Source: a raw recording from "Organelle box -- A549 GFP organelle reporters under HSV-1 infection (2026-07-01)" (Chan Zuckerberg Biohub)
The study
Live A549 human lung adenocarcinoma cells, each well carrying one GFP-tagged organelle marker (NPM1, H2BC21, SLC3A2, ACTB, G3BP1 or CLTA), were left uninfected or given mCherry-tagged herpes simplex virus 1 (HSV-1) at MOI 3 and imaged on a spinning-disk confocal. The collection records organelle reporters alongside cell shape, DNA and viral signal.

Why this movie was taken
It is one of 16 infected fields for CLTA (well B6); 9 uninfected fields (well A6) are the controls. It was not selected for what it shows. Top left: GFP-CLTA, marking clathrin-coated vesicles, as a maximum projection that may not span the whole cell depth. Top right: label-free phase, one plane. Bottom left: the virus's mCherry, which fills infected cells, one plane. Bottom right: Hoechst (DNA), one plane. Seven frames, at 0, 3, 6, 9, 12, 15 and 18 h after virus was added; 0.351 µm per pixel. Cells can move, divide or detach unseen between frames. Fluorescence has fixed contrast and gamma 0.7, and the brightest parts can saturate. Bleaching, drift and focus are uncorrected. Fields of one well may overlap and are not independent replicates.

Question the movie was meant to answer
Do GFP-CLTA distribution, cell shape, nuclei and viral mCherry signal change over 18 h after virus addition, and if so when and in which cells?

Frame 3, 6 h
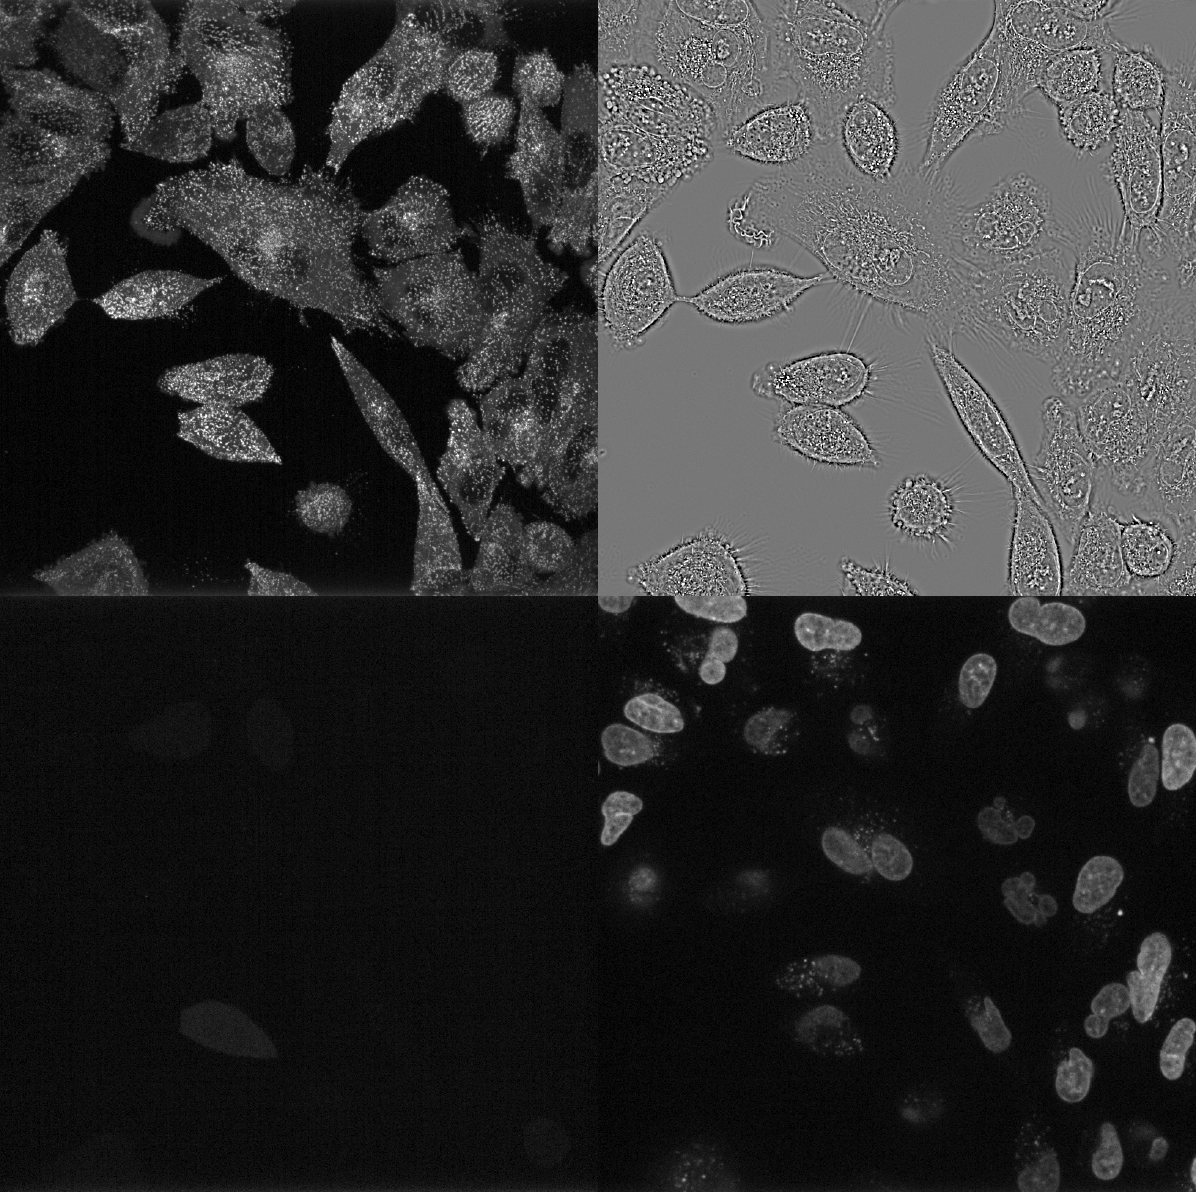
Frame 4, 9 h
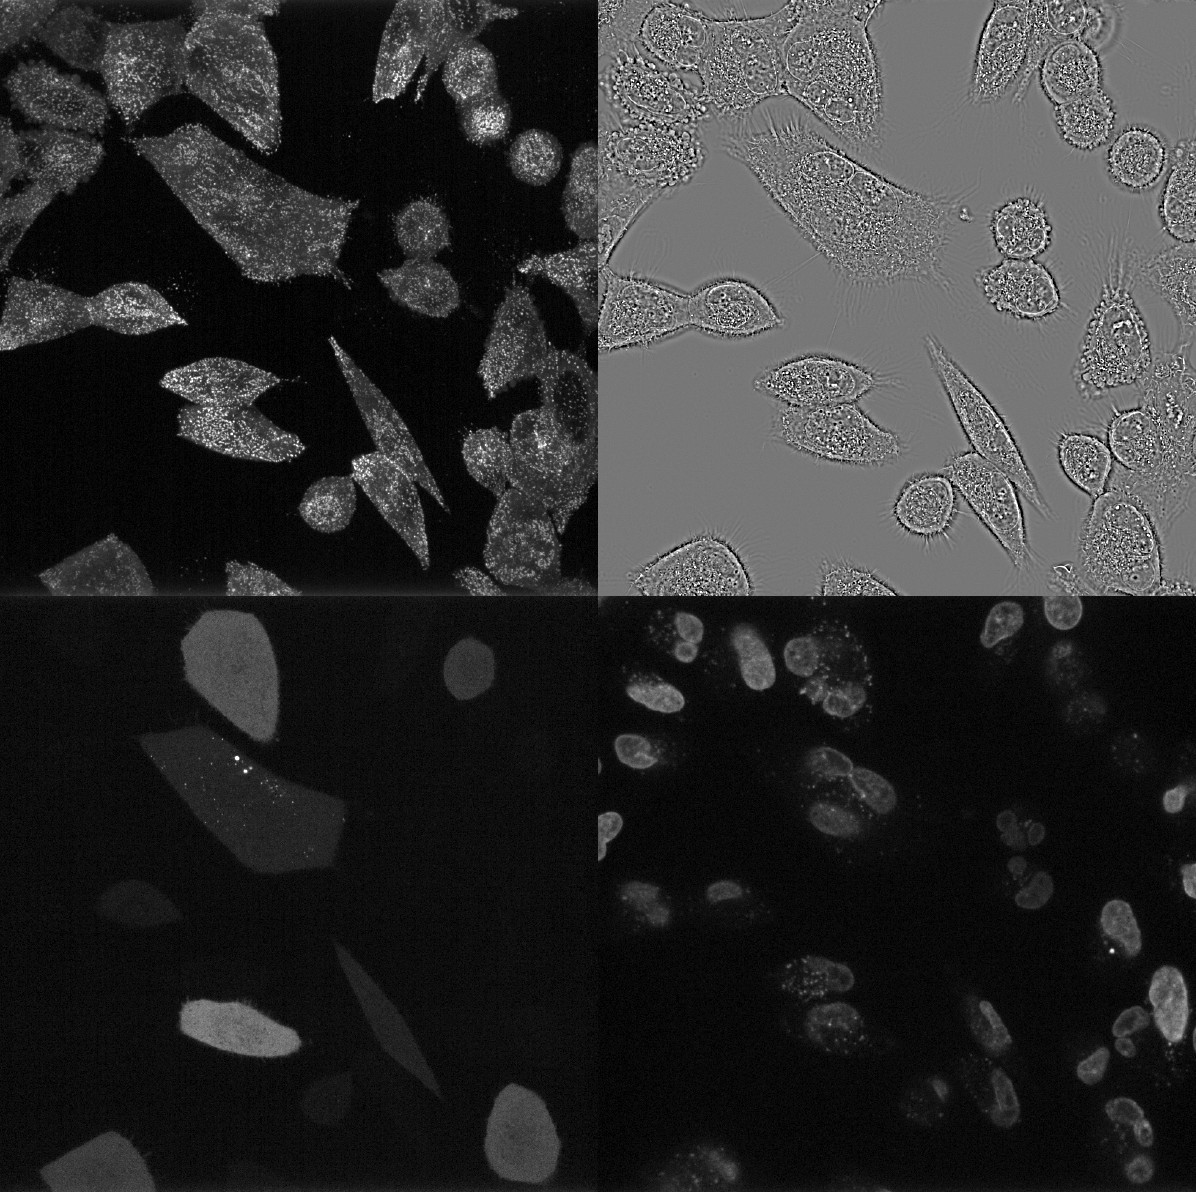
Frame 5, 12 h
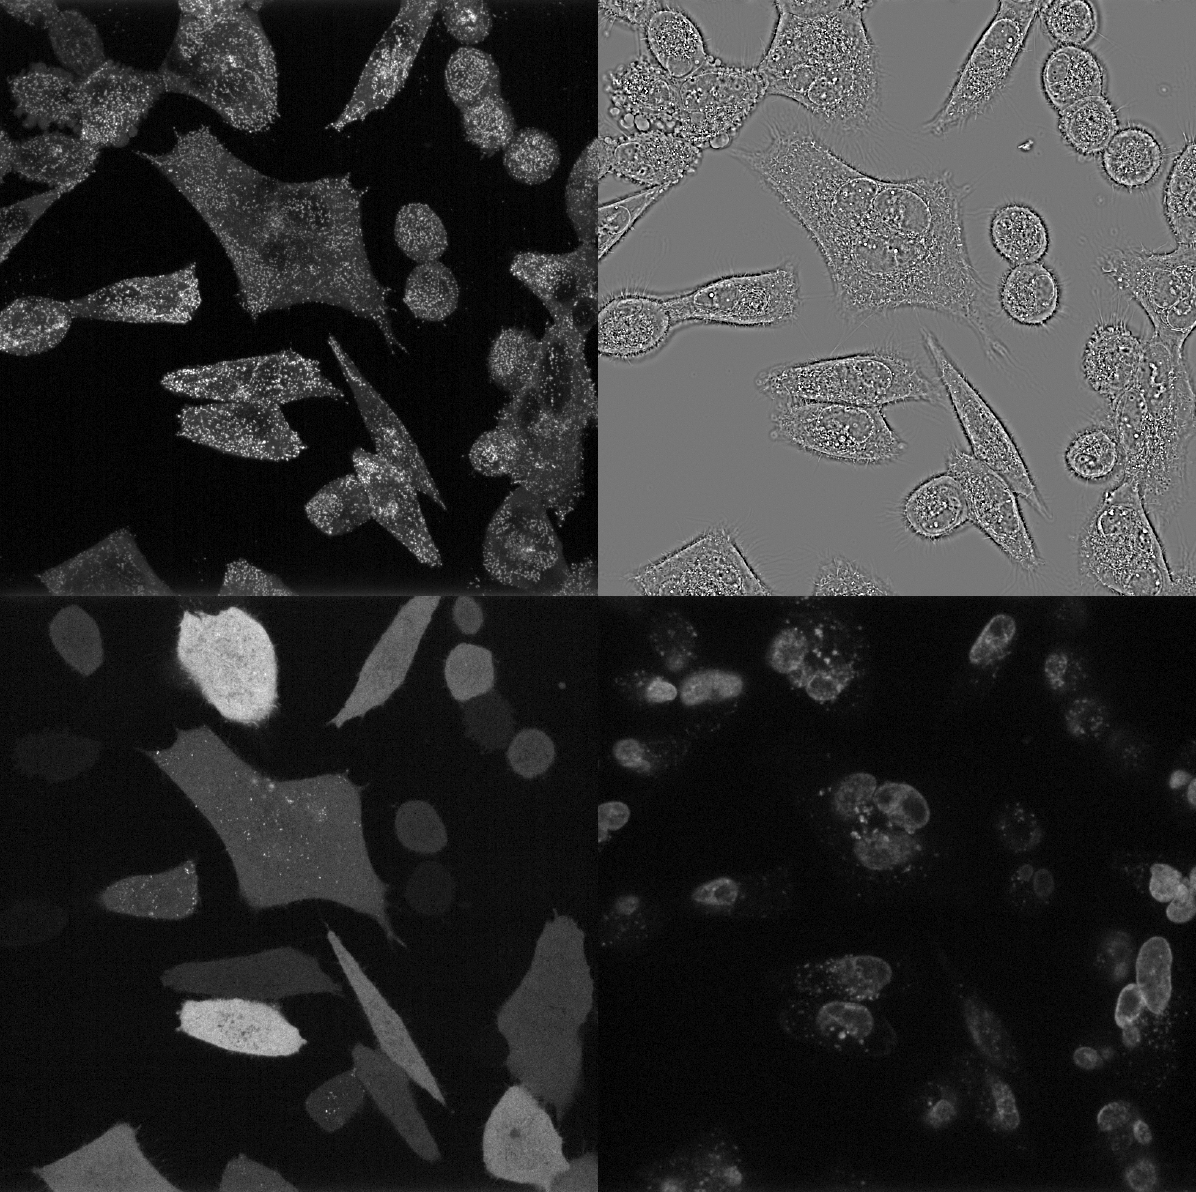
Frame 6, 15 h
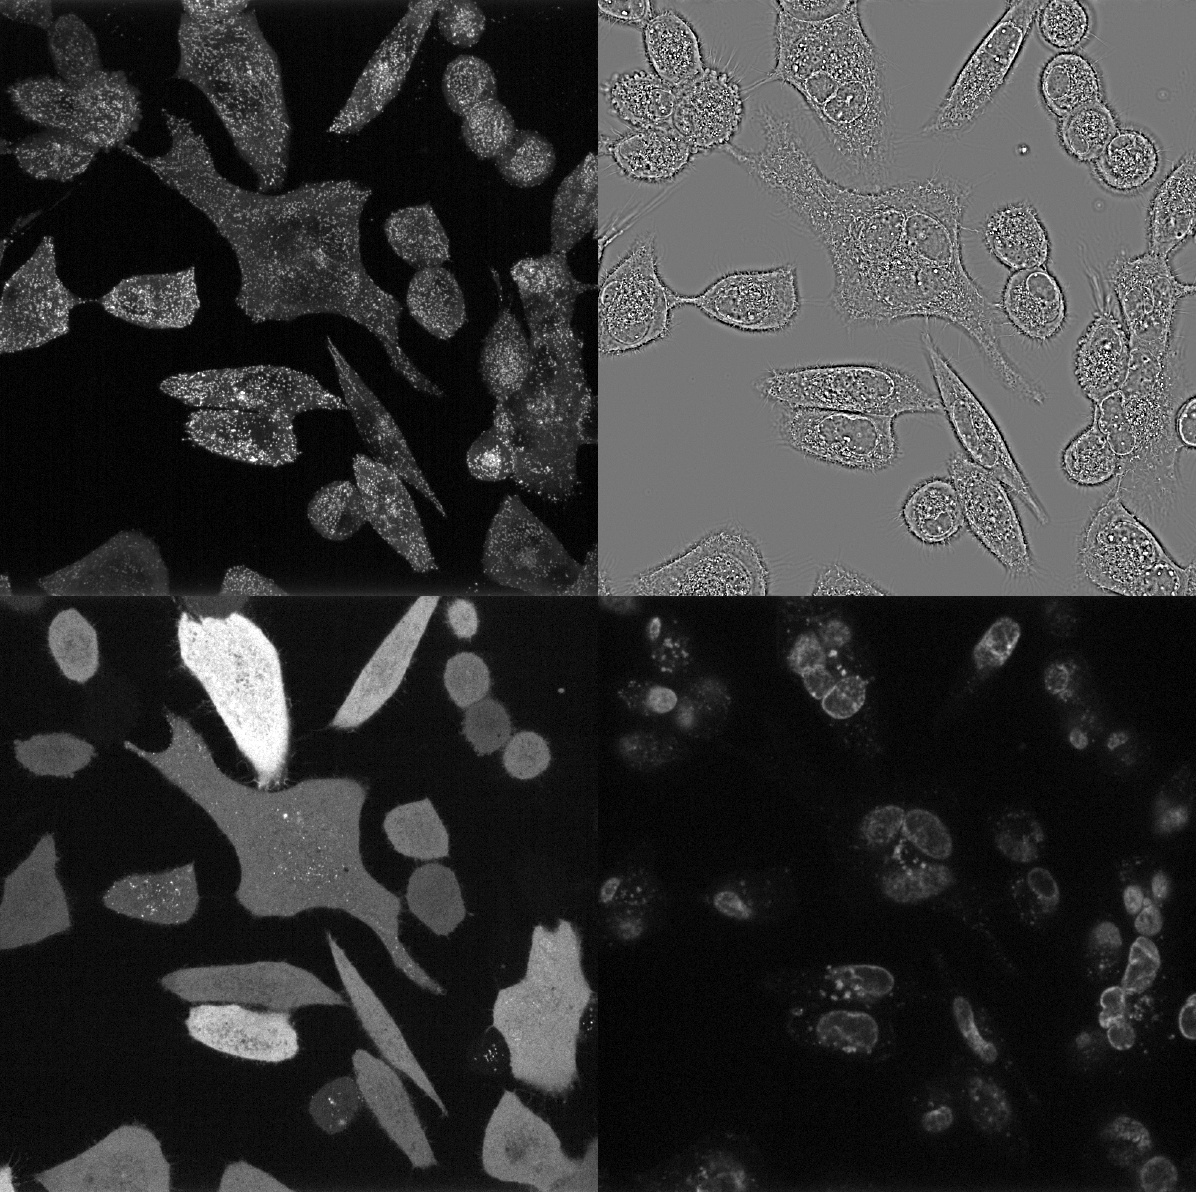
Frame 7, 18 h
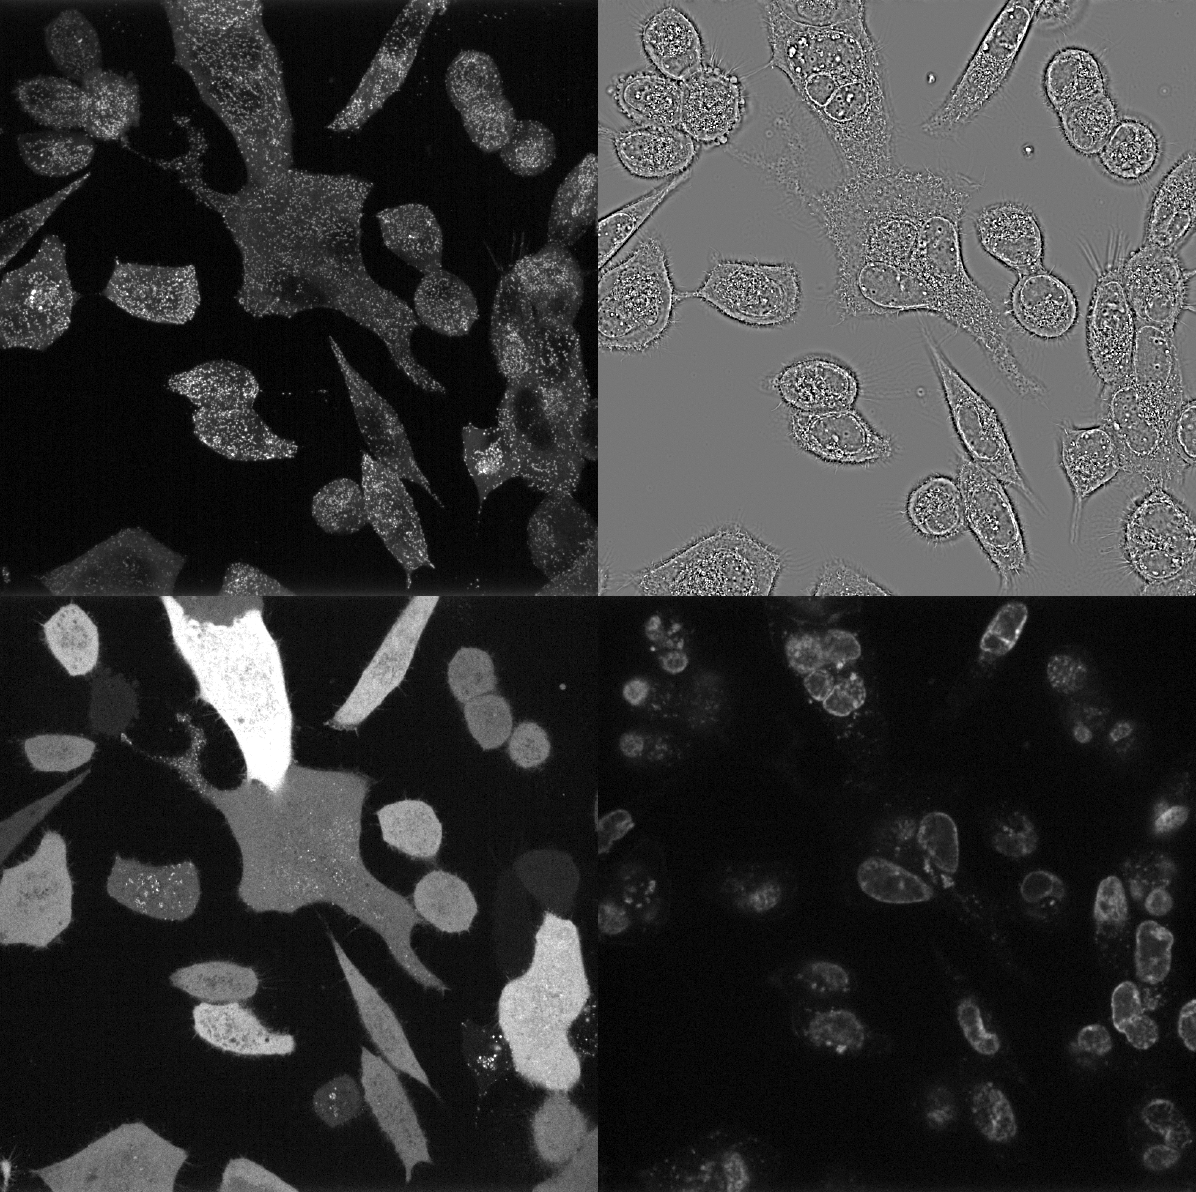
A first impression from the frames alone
Probable fusion converts a negative binucleate cell into a three-nucleus, mCherry-positive cell that stays spread. Seen: two faintly positive compact cells border the negative central cell at 6 h. At 9 h both are gone as separate bodies. The central cell then has evenly distributed, dim mCherry and three nuclei, with no clathrin cluster, and it stays spread to 18 h. Known: HSV-1 glycoproteins can fuse cells, but extensive fusion usually needs syncytial mutations. Inference: content mixing would explain the sudden, dim, uniform signal, and sharing cortex with a large spread cell may let the product resist rounding. Against it, multinucleate cells were present before infection, and the gap between frames is 3 h.

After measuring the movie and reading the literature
One probable fusion in herpes-infected lung cells
Between 6 and 9 hours after herpes virus was added, one large two-nucleus lung cell with no detectable viral signal became a three-nucleus, virally red cell while a faintly red neighbour disappeared; fusion of the two is the simplest reading, but the moment itself fell between frames.

What cannot be shown comes first: no frame lies between 6 and 9 h, no channel marks membranes, and no fusion-deficient virus was filmed. Fusion is inferred.

The central A549 cell has two nuclei at 0, 3 and 6 h, and at 6 h its mCherry is at background (17 units; 40 in two compact cells above it). At 9 h it has three full-sized nuclei in one phase outline, and the left compact cell is no longer separate. The nuclei stay together at 12 and 15 h.

mCherry runs across them without a step (CV 0.05-0.06). This is supportive, not decisive: 5 of 6 contacts between separate-looking cells show a step on at least one frame, but one in field_B_6_9 is just as flat, and one fades to 0.09-0.11.

Two parts of the first account fail. Only one compact cell fits in the central cell; adding both would give five nuclear bodies. The other more likely joined the cell above, which went from one bilobed nucleus to at least three bodies. And mixing cannot supply the red signal: the total at 9 h is about 27 times the compact cell's at 6 h, so most is newly made.

How often? Of 14 whole positive cells at 6 h, 2 are no longer separate at 9 h, both here; 0 of 9 in the other three infected fields (by eye). From 9 to 12 h field_B_6_9 adds one candidate, with a distinctive nucleus appearing in a formerly negative neighbour. field_B_6_11 is ambiguous because a third cell is unaccounted for. field_B_6_8 gave none. Two uninfected fields showed none by eye. All infected fields share one well.

Fusion is my choice at about 65%. Detachment plus independent infection leaves the third nucleus unexplained; overlap is possible in one plane, more so since equal neighbours show no step; division is disfavoured by nuclear size, though Hoechst mass was inconclusive.

Could the data handling produce it? mCherry and Hoechst are single planes, so a hidden or overlapping nucleus is possible; GFP is a projection and is not relied on. Three-hour sampling hides the event. Contrast and gamma cannot add a nucleus; mCherry saturation at 9 h is negligible.

The viral cause, the neighbour's infection status and resistance to rounding are untested. The record reports none of this. PMC5962101 calls fusion rare in HSV-1 infections, and PMC10675736 shows a small amount with strain HN19. What remains new is a probable live example in A549.

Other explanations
1. The compact cell detached or crawled off and the central cell became infected independently: about 15%. For: rounding and movement are common; most mCherry is newly made. Against: no account of a third full-sized nucleus.
2. An overlapping or underlying cell supplies the third nucleus: about 13%. For: single plane; in field_B_6_8 one cell lies against and partly around another; equally bright neighbours show no step (1 of 6 contacts). Against: one phase outline at 9 h; donor and recipient differed in mCherry at 6 h; three nuclei together for at least 6 h.
3. Nuclear division, lobing, or a hidden third nucleus: about 5%. For: Hoechst mass does not exclude it. Against: two nuclei in three successive frames, no mitotic figure, total area up from 3385 to 4247 px.
4. Engulfment: about 2%. For: bright mCherry puncta. Against: no vacuole or enclosed rim seen.
Display and processing: see full report.

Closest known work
Nearest opened: PMC5962101 (passages): says cell fusion rarely occurs in HSV-1 infections, becomes massive with salubrinal or Syn mutations, depends on gB, gD, gH/gL and accessory proteins; gB A855V prefers uninfected neighbours, gK Syn mutants infected ones. Same: HSV-1 cell fusion, MOI 3, 12 h window. Differs: mainly Vero, endpoint population assays, drugs or mutants.
PMC10675736 (passages): HSV-1 HB94 strongly fuses cells, HN19 shows only a small portion of membrane fusion at 24 h; syncytia assayed in fixed Vero cells. Same: limited fusion without an engineered Syn mutation.
PMC13556964 (passages): review of syncytium-forming HSV-1; no matching live A549 event in the passages read.
Not opened, abstract openings only: PMC10892784 (hyperfusogenic ANG gB), PMC8472851 (review of fusion glycoproteins).
Left as new: only a probable live case, in A549 with this reporter stock, of a positive cell joining an mCherry-negative neighbour by 9 h.

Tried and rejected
Flat mCherry as proof of fusion: rejected; a separate-looking contact in field_B_6_9 is equally flat. mCherry dilution as evidence of mixing: rejected, about 27-fold too much signal. Both compact cells entering the central cell: rejected on nuclear count. Hoechst mass balance: inconclusive. field_B_6_11 as a clear repeat: rejected; a tall cell with a large bright nucleus seen there at 9 h is not found at 12 h, and the merged-looking outline covers its former place, so detachment and cell movement are not excluded. Very low-threshold mCherry segmentation merged the whole field and its areas were discarded; higher-threshold later frames still merge touching cells. One profile in field_B_6_9 crossed background and was dropped. Nuclei per outline across all fields: not done, as control outlines are not resolvable.

